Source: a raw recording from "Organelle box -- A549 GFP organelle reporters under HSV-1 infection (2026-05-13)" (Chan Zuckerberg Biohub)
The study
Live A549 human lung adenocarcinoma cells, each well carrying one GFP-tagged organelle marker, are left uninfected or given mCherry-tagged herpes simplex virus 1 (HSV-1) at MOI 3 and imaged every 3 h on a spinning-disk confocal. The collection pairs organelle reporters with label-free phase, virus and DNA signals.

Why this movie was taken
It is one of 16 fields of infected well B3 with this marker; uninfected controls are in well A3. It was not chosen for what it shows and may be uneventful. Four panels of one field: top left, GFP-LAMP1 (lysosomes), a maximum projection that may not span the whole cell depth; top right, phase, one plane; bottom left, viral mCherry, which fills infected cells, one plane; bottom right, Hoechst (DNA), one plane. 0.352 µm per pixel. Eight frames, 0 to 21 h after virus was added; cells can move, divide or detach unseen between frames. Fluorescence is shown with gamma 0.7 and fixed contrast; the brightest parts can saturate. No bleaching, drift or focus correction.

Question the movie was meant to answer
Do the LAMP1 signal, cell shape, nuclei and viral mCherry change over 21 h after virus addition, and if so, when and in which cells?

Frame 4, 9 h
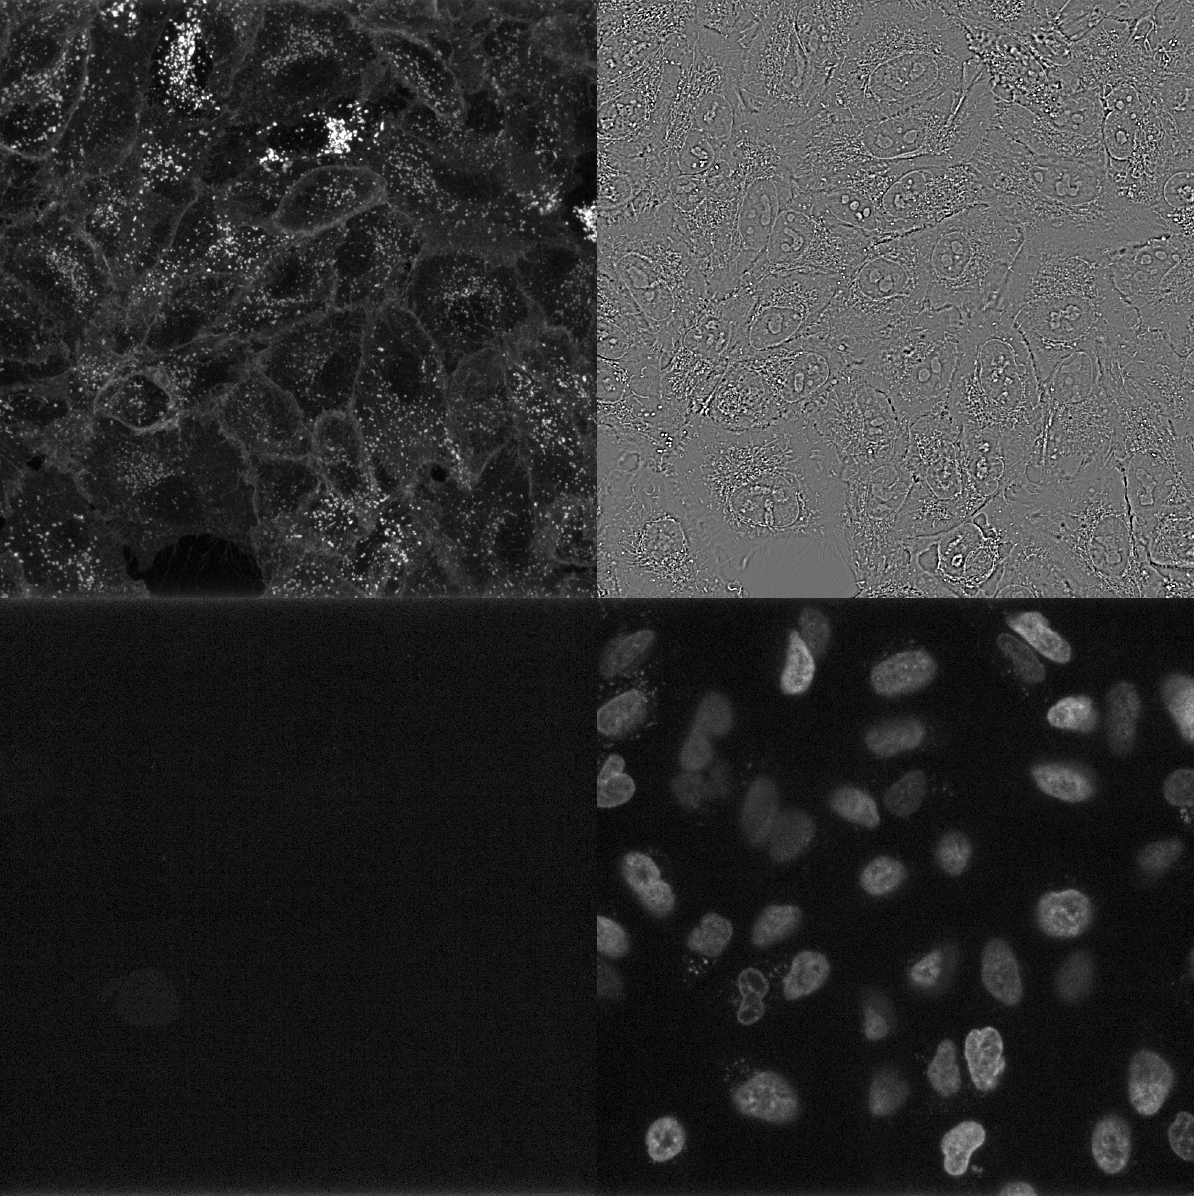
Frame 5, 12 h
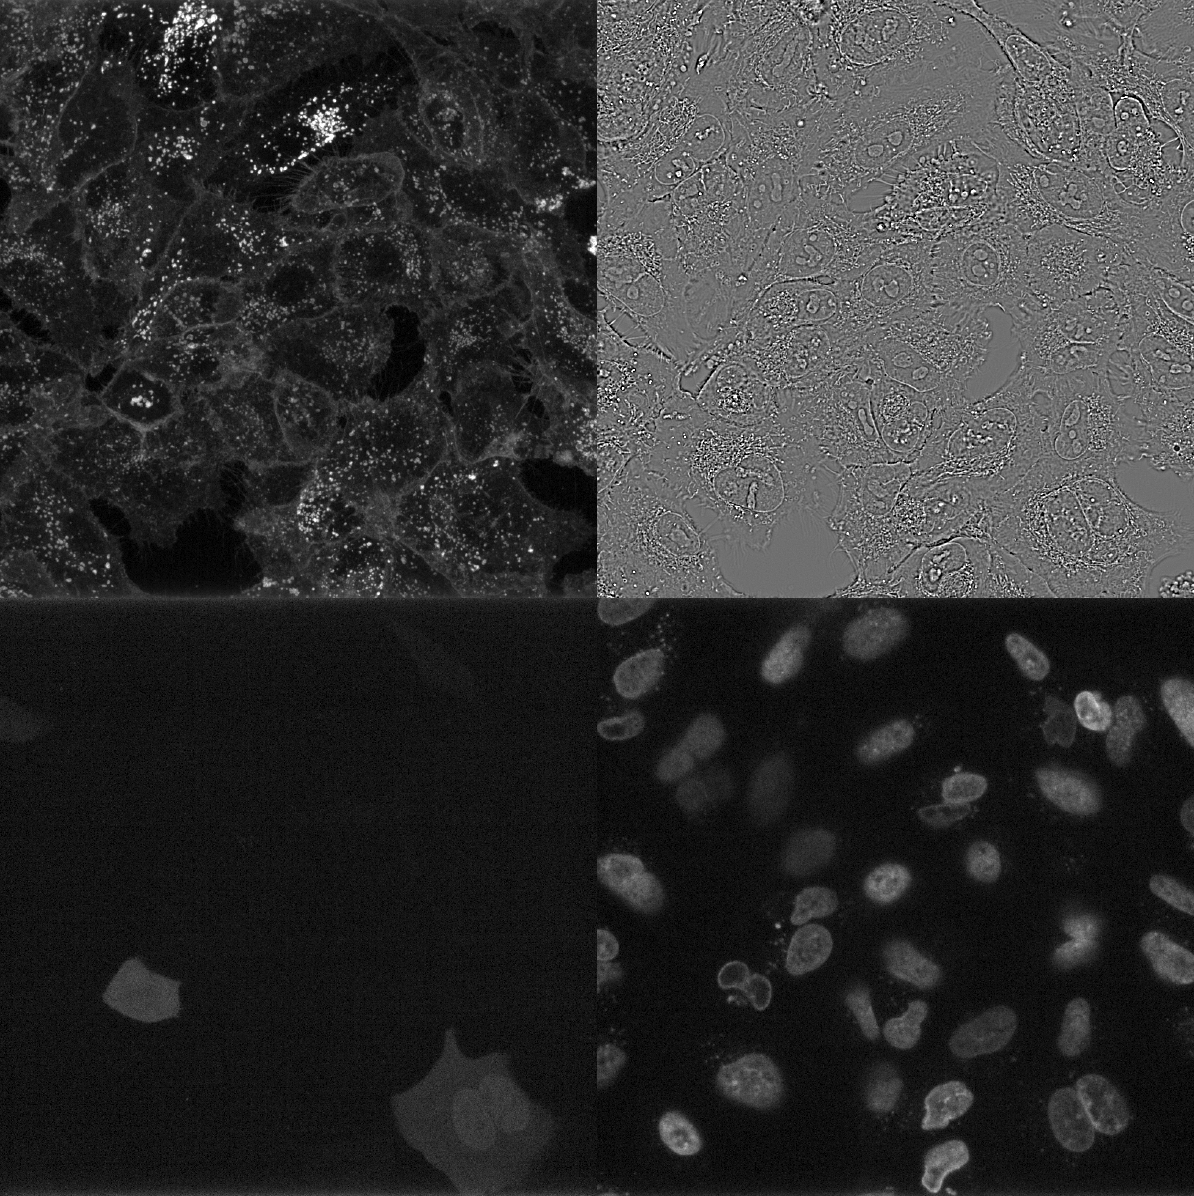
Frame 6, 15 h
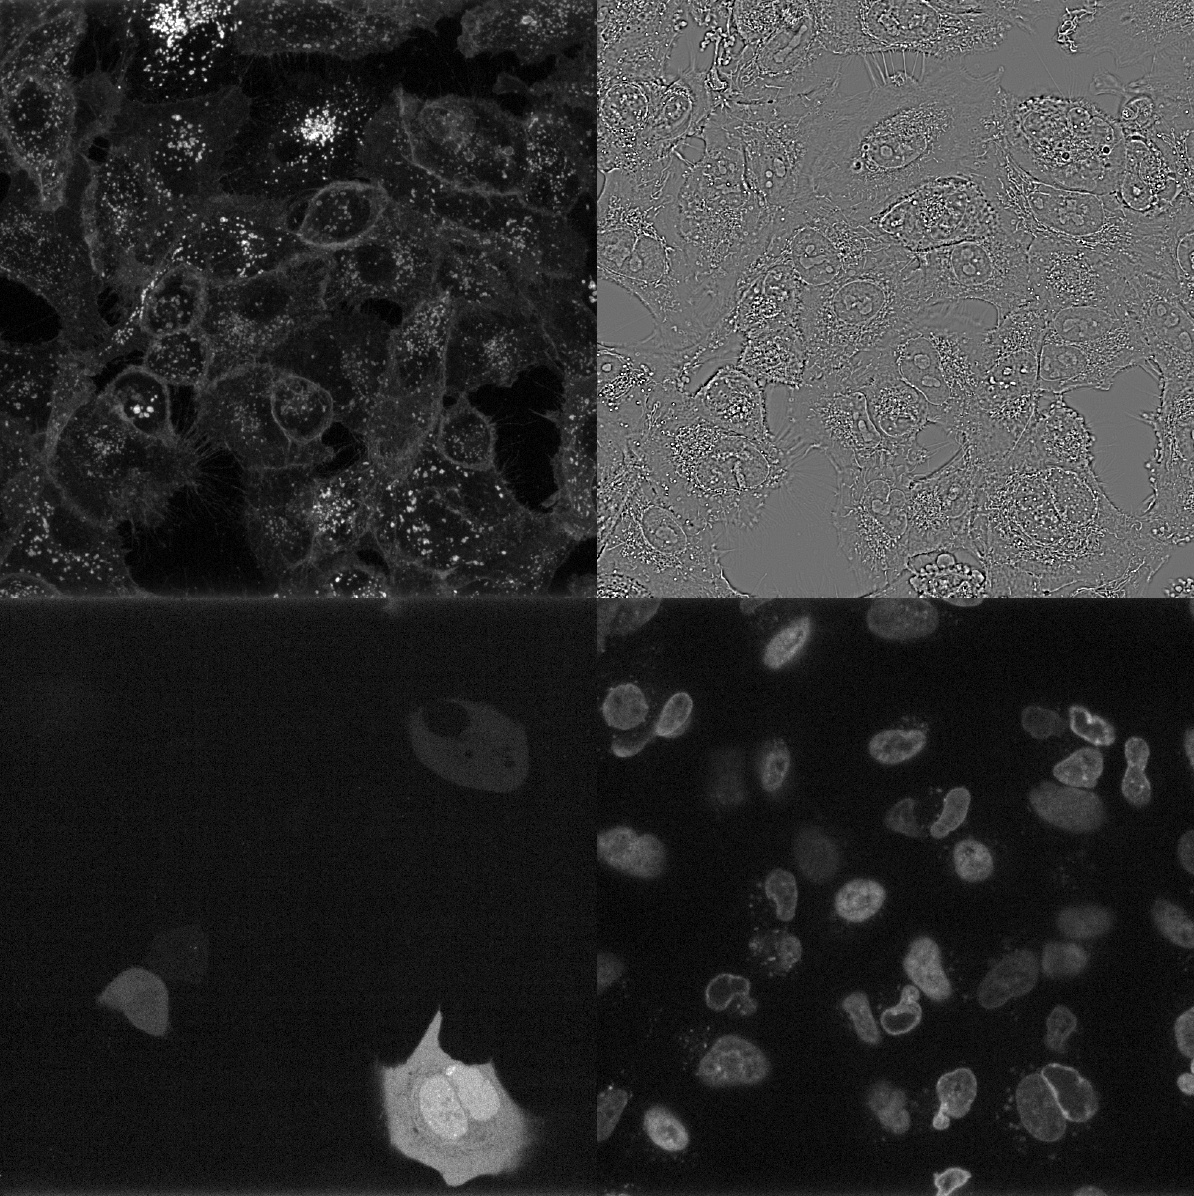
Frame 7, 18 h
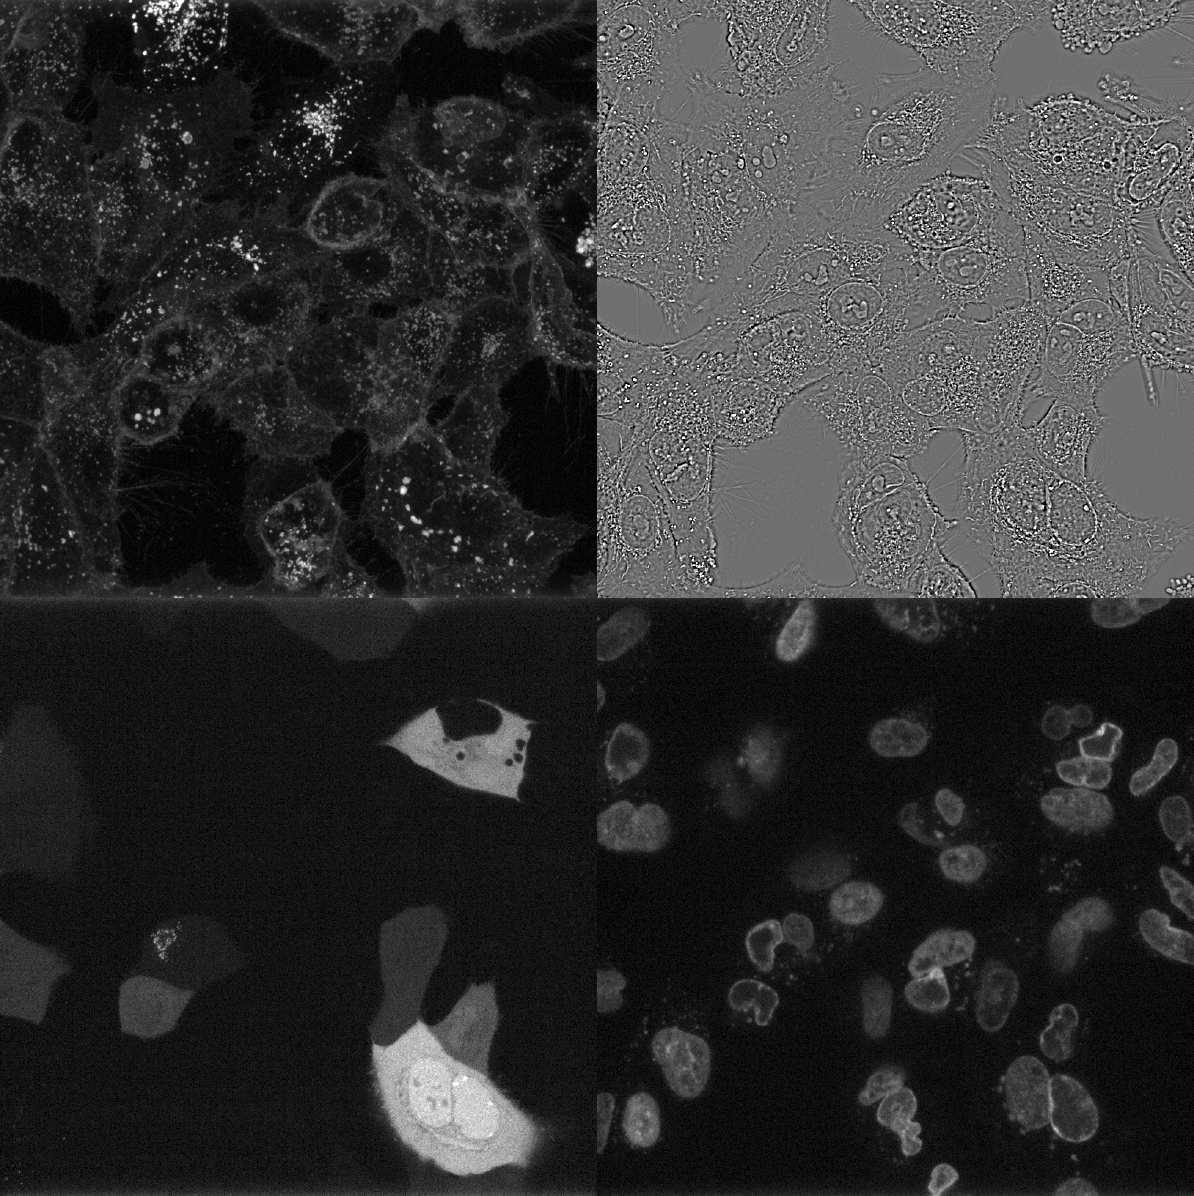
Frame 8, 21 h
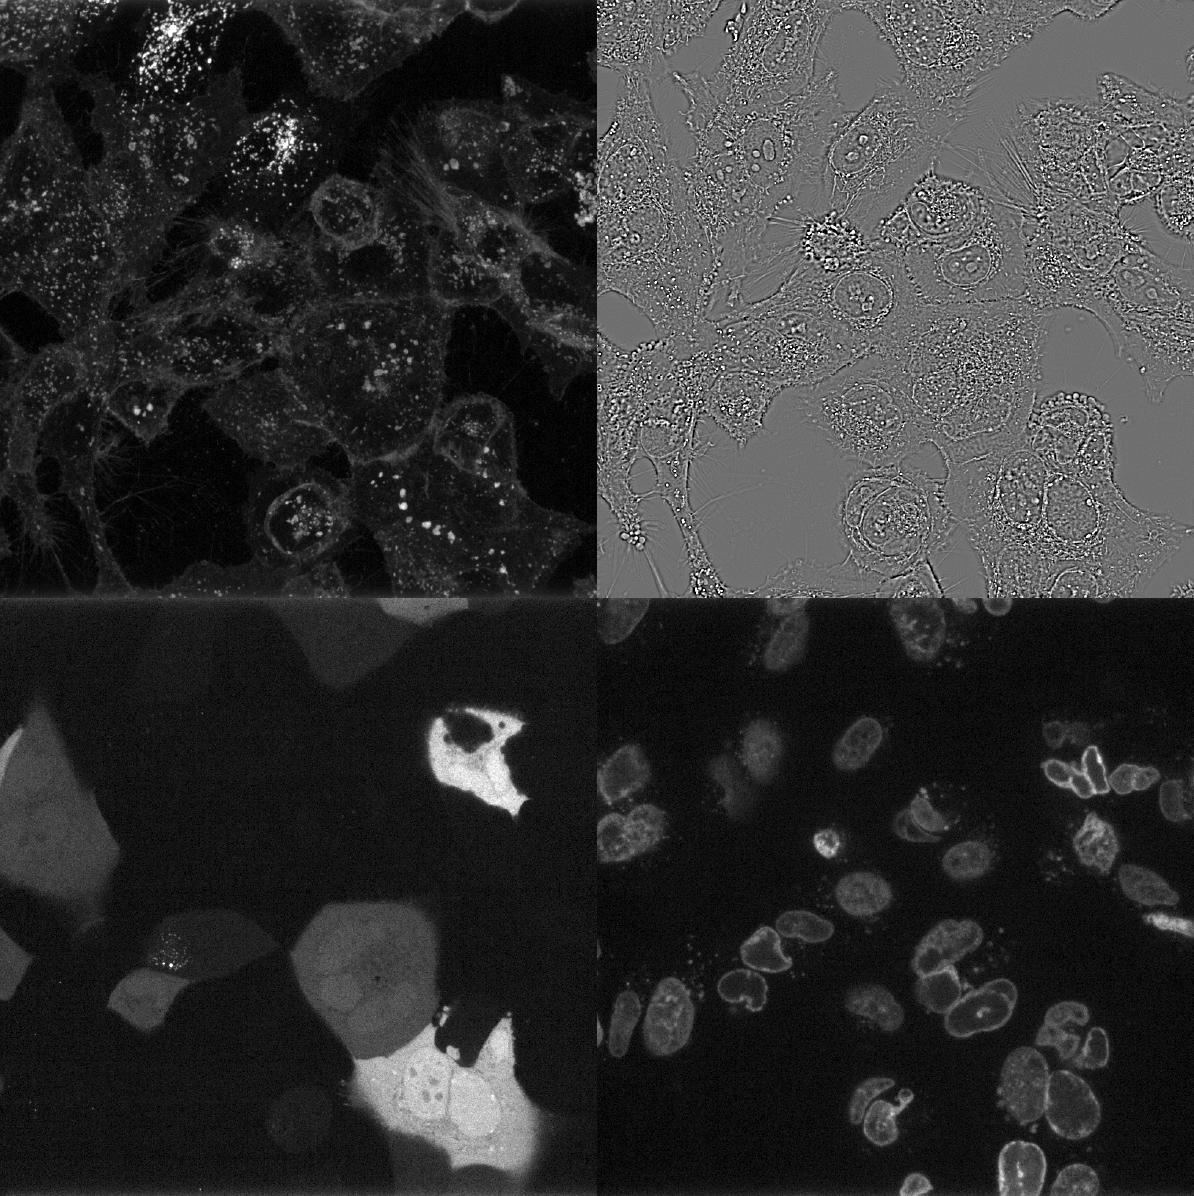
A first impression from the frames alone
Probable live cell-in-cell nesting, with a faintly infected cell inside an mCherry-negative host. Seen: two cells lie side by side at 15 h. At 18 h the lysosome-packed cell has rounded inside a LAMP1 ring, and at 21 h it is round and faintly mCherry-positive within a wider mCherry-negative cell whose nucleus is a crescent. Established: entotic vacuoles can acquire LAMP1 and bend the host nucleus. Inference: infection-linked contraction may drive a cell into its neighbour, which would carry virus into a host without extracellular release or, alternatively, lead to its destruction. The background does not predict this. Overlap in the LAMP1 projection could mimic it.

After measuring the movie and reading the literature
A rounded infected cell appears nested in a neighbour
In one herpes-treated field, one rounded cell that has just begun to glow with the viral marker ends up ringed by a neighbour whose nucleus is bent around it, but the images cannot show whether it is sealed inside, stays there, or does this because of the virus.

Enclosure, fate and a role for the virus could not be tested: the movies contain no z-sections, the figure looks complete only in the last frame, and there is one well per condition. What follows concerns one event, found in four infected fields viewed and in neither of two controls.

That event is really in the pixels. At 15 h a lysosome-packed cell with a lobed nucleus lies beside a spread cell. By 18 h it has moved about 19 µm over or into that neighbour; it is still polygonal. At 21 h it is a near-circular disc 23 µm across and newly mCherry-positive, 29.3 against a background of 19.6. The surrounding cell stays near 20, and its LAMP1 signal exceeds cell-free ground in all eight sectors. Hoechst shows two nuclei in one plane, the outer bent around the disc. The sharp mCherry edge argues against fusion.

I infer that the cell pressed deeply into its neighbour or was enclosed by it, at about 55%; a sealed vacuole is about 35%. The LAMP1 projection could by itself make a cell lying on top look ringed; the single-plane mCherry and Hoechst panels argue against simple stacking but not against a deep dent.

Several measurements went against nesting. A free rounded cell in the same field has an equally bright LAMP1 ring (62 against 68) and later spreads. The sector test separates it from the target only modestly (lowest sectors 11.6 and 13.1). In B_3_8 a rounded cell beside a gap has a crescent nucleus without a visible host. In B_3_6 a round infected cell bent its neighbour's nucleus at 12 h but lay beside an oval nucleus at 15 h. Ring and crescent are therefore not diagnostic here.

The viral part is weakest. An mCherry-negative cell is not a proven uninfected one: the free rounded cell was negative at 15 h and positive at 18 h. Another probable pair in the main field shows no mCherry in either cell. An unblinded survey of all frames of five other movies found no second event of this exact kind, which supports no rate comparison. Virus transfer and destruction of the inner cell were not observed.

The record reports no results and has no paper. Entosis among adherent, rounding cells is known (PMC5505699), as are crescent outer nuclei and a 1-3% baseline in liver cancer lines (PMC10787830). I found no HSV-1 cell-in-cell report, which is weak evidence of absence. What remains new is one possible case of a known kind. The archive's phase and GFP stacks could test enclosure; a blinded count over all 25 fields could compare these two wells, and replicate wells would be needed to link it to infection.

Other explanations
1. Rounded cell resting on or denting a spread neighbour, no enclosing vacuole, about 40%. For: LAMP1 projection; reversible rounding of c2; B_3_6 pair in which the bent nucleus looked oval beside a still-separate cell by 15 h; crescent without a visible host in B_3_8. Against: two nuclei share one plane and outer signal is found in all eight sectors; a deep dent could still do both.
2. One binucleate or fusing cell, under 5%. For: multinucleate A549 cells exist here, including in a control. Against: mCherry steps from about 30 to 20 at a sharp edge, which shared cytoplasm would not allow.
3. Drift, focus, display or bleed-through, under 3%. Against: four channels agree on one boundary; background is row-matched; the LAMP1-dark zone inside the rim is still mCherry-positive.
4. Infection-independent A549 cell-in-cell formation (a sub-reading of the main explanation). Two controls without a case cannot exclude a rate of a few per cent; adherent liver cancer lines show 1-3% in normal conditions.

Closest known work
Nearest opened: PMC5505699 (passages): entosis among adherent epithelial cells after Cdc42 depletion, driven by mitotic rounding, with LAMP1 transiently recruited to the vacuole. Same: an adherent cell rounds and nests. Differs: mitosis and Cdc42, no virus.
PMC10787830 (opened, passages): entosis in adherent liver cancer cells; round inner cell, crescent outer nucleus, LAMP1 high in inner cells, 1-3% baseline. Same morphology. Differs: Rnd3 loss or starvation, no virus, internalization verified by electron microscopy.
PMC5425256 (abstract only): vaccinia F11 drives RhoC-ROCK contraction; contraction and blebbing are common in viral cytopathic effect. Differs: abstract mentions no nesting; another virus.
PMC9102690 (opened; no match for virus/viral/A549/LAMP1) and PMC10907354 (opened; no match for virus/viral/infect/A549): entosis reviews; the latter's abstract gives the crescent nucleus.
PMC10544585 (opened; no match for virus/viral/A549); PMC10381133 (opened; virus only in a liver cell-in-cell context).
What is left as new: one apparent nesting event in an HSV-1-treated A549 well. Ten searches found no HSV-1 cell-in-cell report. I recall EBV 'in-cell infection' work that my searches did not retrieve; it is a lead only.

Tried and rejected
Watershed split of the two nuclei mis-seeded, putting most of both in one label; replaced by sector profiles. Solidity of the B_3_6 nuclei merged neighbours, so its recovery rests on inspection only.
Main-field candidates: c1 near (343,213), ringed cell beside a crescent nucleus at 15-21 h, mCherry-negative, LAMP1 signal at or above 19.8 in all sectors at 15 and 21 h: probable second nested or overlapping pair. c3 near (470,130), mCherry hole open to the cell's upper edge at 15-18 h, closed by a thin strip at 21 h: overlap or partial wrapping. c2 near (465,435): ringed but a free rounded cell.
B_3_8 near (415,460), 6-12 h: ringed cell with a crescent nucleus beside a gap, no clear second nucleus inside it; B_3_8 near (320,400): neighbour pressed beside an infected cell, not nested.
Multinucleate cells in A_3_1 and a mitotic cell in A_3_5 are not nesting.
Added at review: the eight-sector test on control cells, and the remaining frames of all five other movies. These weakened the ring, crescent and sector evidence, so I lowered the probabilities.

